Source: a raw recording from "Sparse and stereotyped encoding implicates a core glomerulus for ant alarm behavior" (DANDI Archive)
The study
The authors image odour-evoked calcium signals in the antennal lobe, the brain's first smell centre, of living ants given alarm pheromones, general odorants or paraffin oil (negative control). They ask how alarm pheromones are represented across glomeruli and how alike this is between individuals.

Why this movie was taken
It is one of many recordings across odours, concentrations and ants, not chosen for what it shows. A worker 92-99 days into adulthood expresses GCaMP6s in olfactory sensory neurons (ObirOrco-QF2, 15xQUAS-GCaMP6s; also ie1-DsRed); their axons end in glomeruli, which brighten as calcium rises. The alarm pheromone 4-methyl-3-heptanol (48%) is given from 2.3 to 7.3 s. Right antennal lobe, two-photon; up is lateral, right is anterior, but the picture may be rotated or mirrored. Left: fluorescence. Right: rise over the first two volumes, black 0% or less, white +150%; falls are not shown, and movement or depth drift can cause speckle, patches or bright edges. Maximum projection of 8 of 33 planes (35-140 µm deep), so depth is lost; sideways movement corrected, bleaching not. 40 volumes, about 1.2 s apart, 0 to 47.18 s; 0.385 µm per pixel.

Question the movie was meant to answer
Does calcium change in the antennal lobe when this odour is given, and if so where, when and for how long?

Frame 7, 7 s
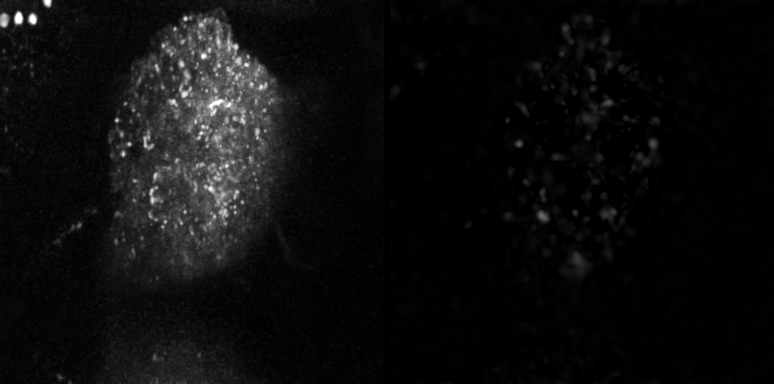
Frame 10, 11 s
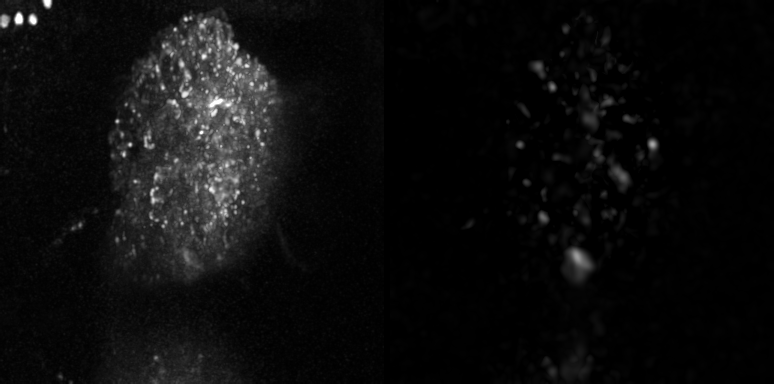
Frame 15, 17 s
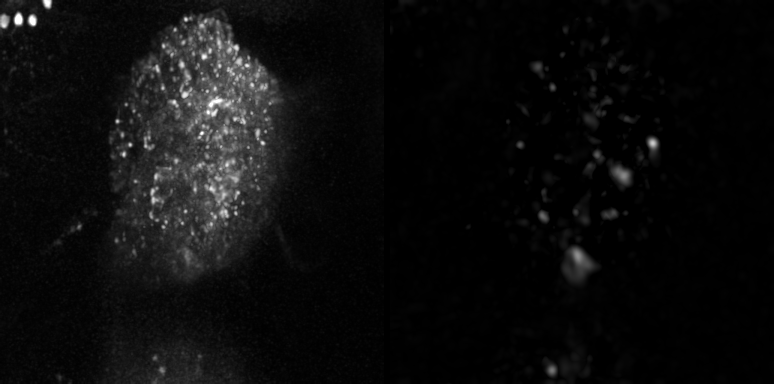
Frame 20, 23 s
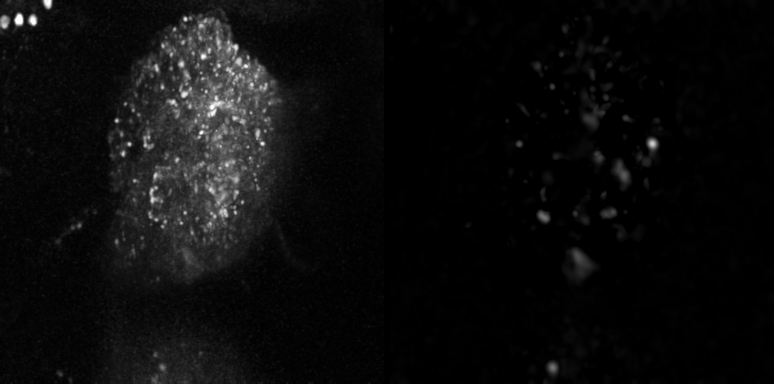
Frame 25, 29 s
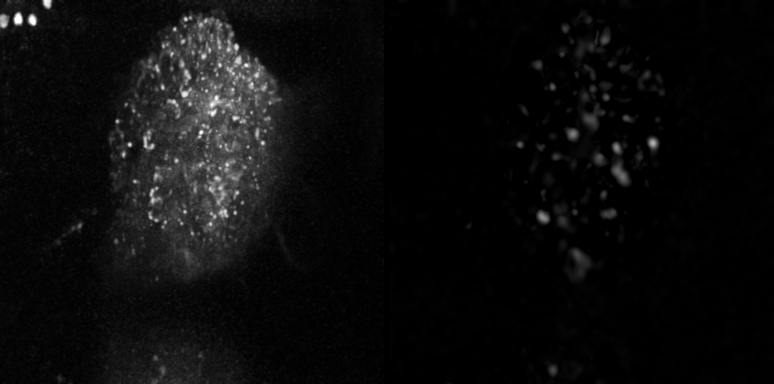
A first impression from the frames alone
Two inputs start together, but one empties while the other is still loading, and the second is still raised 40 s after a 5 s puff. Frames: both sites start at about 6-8 s. The medial territory plateaus at about 10-16 s and is near rest by 41 s. The anterior site climbs to about 22 s and is still raised at 47 s, even after most displaced-looking spots vanish. Knowledge: GCaMP6s usually decays within seconds, so sensor kinetics alone do not explain either tail. Inference: a shared vapour tail read by receptors of different sensitivity, receptor-specific after-firing, or weak presynaptic inhibition at the anterior site could hold the alarm signal after the source is gone. A code in which the ratio of two sites changes with time could tell the ant how old the alarm is.

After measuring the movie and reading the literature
A tiny spot keeps a smell signal longer
After a five-second puff of alarm scent, one tiny spot in one ant's smell centre peaked later and took longer to fade than a larger patch nearby in all three recordings of that ant, by between about 2 and 19 seconds depending on the recording and on how it was measured.

What is missing comes first: no paraffin-oil trial, no vapour record and no full-depth registration were available, so the cause cannot be settled.

In this ant a five-second puff of 4-methyl-3-heptanol excites few sites, and they do not share a time course. A medial patch and an anterior site leave baseline within a volume or two. The patch peaks near 13-14 s and halves by about 24-27 s; the anterior site peaks near 21 s, halves at 42 s, and is still up 31-41% at 47 s. The reader's observation holds, with one correction: the anterior site is a single spot about 3.4 um across, not a glomerulus.

The order repeats: later peak and later half-decay in 3 of 3 trials of this ant. The size of the gap does not. After bleach correction it is 12 s or more in the main and 12% trials but only 2-6 s in the 48% repeat, where the fitted decay constant is if anything shorter at the spot and both sites end equal. The claim of a higher late level is therefore 2 of 3. In other ants the spot is confirmed in 0 of 3.

Could processing make this? Bleaching makes the medial patch look emptier than it is. The maximum over 8 of 33 planes can turn depth drift into false rises, and fine structure does drift. But drift spots start at frame 3 and vanish at frame 40, while this spot starts with the odour and persists. Averaging over a larger patch is not the reason: 0 of 89 spot-sized pieces of the patch last as long. Exact tail length remains uncertain.

A shared vapour tail read with different sensitivity is the simplest rival. The spot is indeed least affected by dilution, but a sensitive site should plateau sooner, and it peaks later each time. Even the best monotone reading of the patch explains only 45-71% of the spot; smoothing the patch over 9-15 s explains 83-95%. That describes slow integration. It does not say whether receptor, neuron, terminal, or adaptation at the patch is responsible. Small size is no general rule, since area and decay are unrelated over 37 sites.

The source paper could not be opened; a follow-up caption shows published glomerular time series including the 90-day ants. Prolonged, glomerulus-specific receptor-axon calcium is known in flies, and mixed glomerular time courses are known in another ant. What remains new is one sub-glomerular spot in one animal, three times. The alarm-age code is speculation.

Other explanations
1. Shared vapour tail read by sites of different sensitivity. For: the spot keeps most of its response at 12% (60 against 77-100 at 48%; medial 18 against 33-45; third site 2 against 30-58), and half-decay is longer at 48% than 12% for both sites on the display. Against: the more sensitive site should plateau sooner, yet it peaks 5-13 s later in 3 of 3 trials, and an instantaneous monotone reading fits worse in 3 of 3. It may still contribute to every tail. Alone 0.1.

2. Medial adaptation or presynaptic inhibition, the spot being the more faithful site. Not tested; this would also defeat the monotone-reading test. 0.2.

3. Depth drift or shape change. For: structure correlation 0.65, local 0.46-0.5, 8 of 33 planes kept. Against: odour-timed onset in 3 of 3 and persistence at frame 40. 0.1 for the effect, higher for tail length.

4. Bleaching or display formula. It exaggerates the gap in the 48% repeat (13 s displayed, 2-6 s corrected) but not in the main or 12% trials. It does not explain the later peak.

5. Comparing a spot with a large average. Spot-sized pieces of the medial patch, 0 of 89, last as long: rejected.

6. GCaMP6s kinetics alone: same sensor at both sites, normally seconds (established knowledge), unless sensor load differs greatly.

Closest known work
PMC5960692 (opened, passages): nearest. Drosophila receptor-axon calcium is on, off or prolonged depending on glomerulus and odour, and outlasts a 10 s stimulus. Left as new: only the ant, the alarm odour, and a spot smaller than a glomerulus repeated in one animal.

PMC11265976 (opened in part): same species, sensor and odours; whole-glomerulus time series; PGb responses to 3-hexanone decline more slowly in old ants. Differs: age comparison, not two sites in one trial.

PMC6581506 (opened, passages): fly receptor-axon calcium is sustained and its filters differ between glomeruli (VM5d slower than DM1). Differs: long or flickering stimuli.

PMC2841603 (opened, passages): Camponotus glomeruli differ, some phasic, some with slow return or a prolonged tonic part. Differs: projection neurons, 1 s odour, several seconds.

PMC3499765 (opened, passages): firing dynamics depend on receptor family in flies.

PMC4948842 (opening of abstract only, not opened): boutons differ in calcium clearance in mouse cortex; a lead only.

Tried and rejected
Sideways drift: residual 0.4 px or less. Same behaviour as drift spots: no, those step at frame 3 and vanish at frame 40. Small spots slow in general: area and half-decay unrelated over 37 sites in six movies (rho -0.07, p 0.70). Spot as a scaled copy of the medial trace: R2 0.06, 0.56, below 0. Spot as any monotone instantaneous reading: R2 0.61, 0.71, 0.45, below the low-pass in 3 of 3. Averaging over a larger patch as the cause: 0 of 89 medial pieces match. Longer exponential constant in every trial: fails in the 48% repeat. Higher end level in every trial: fails in the same repeat. The spot in other ants: not confirmed.

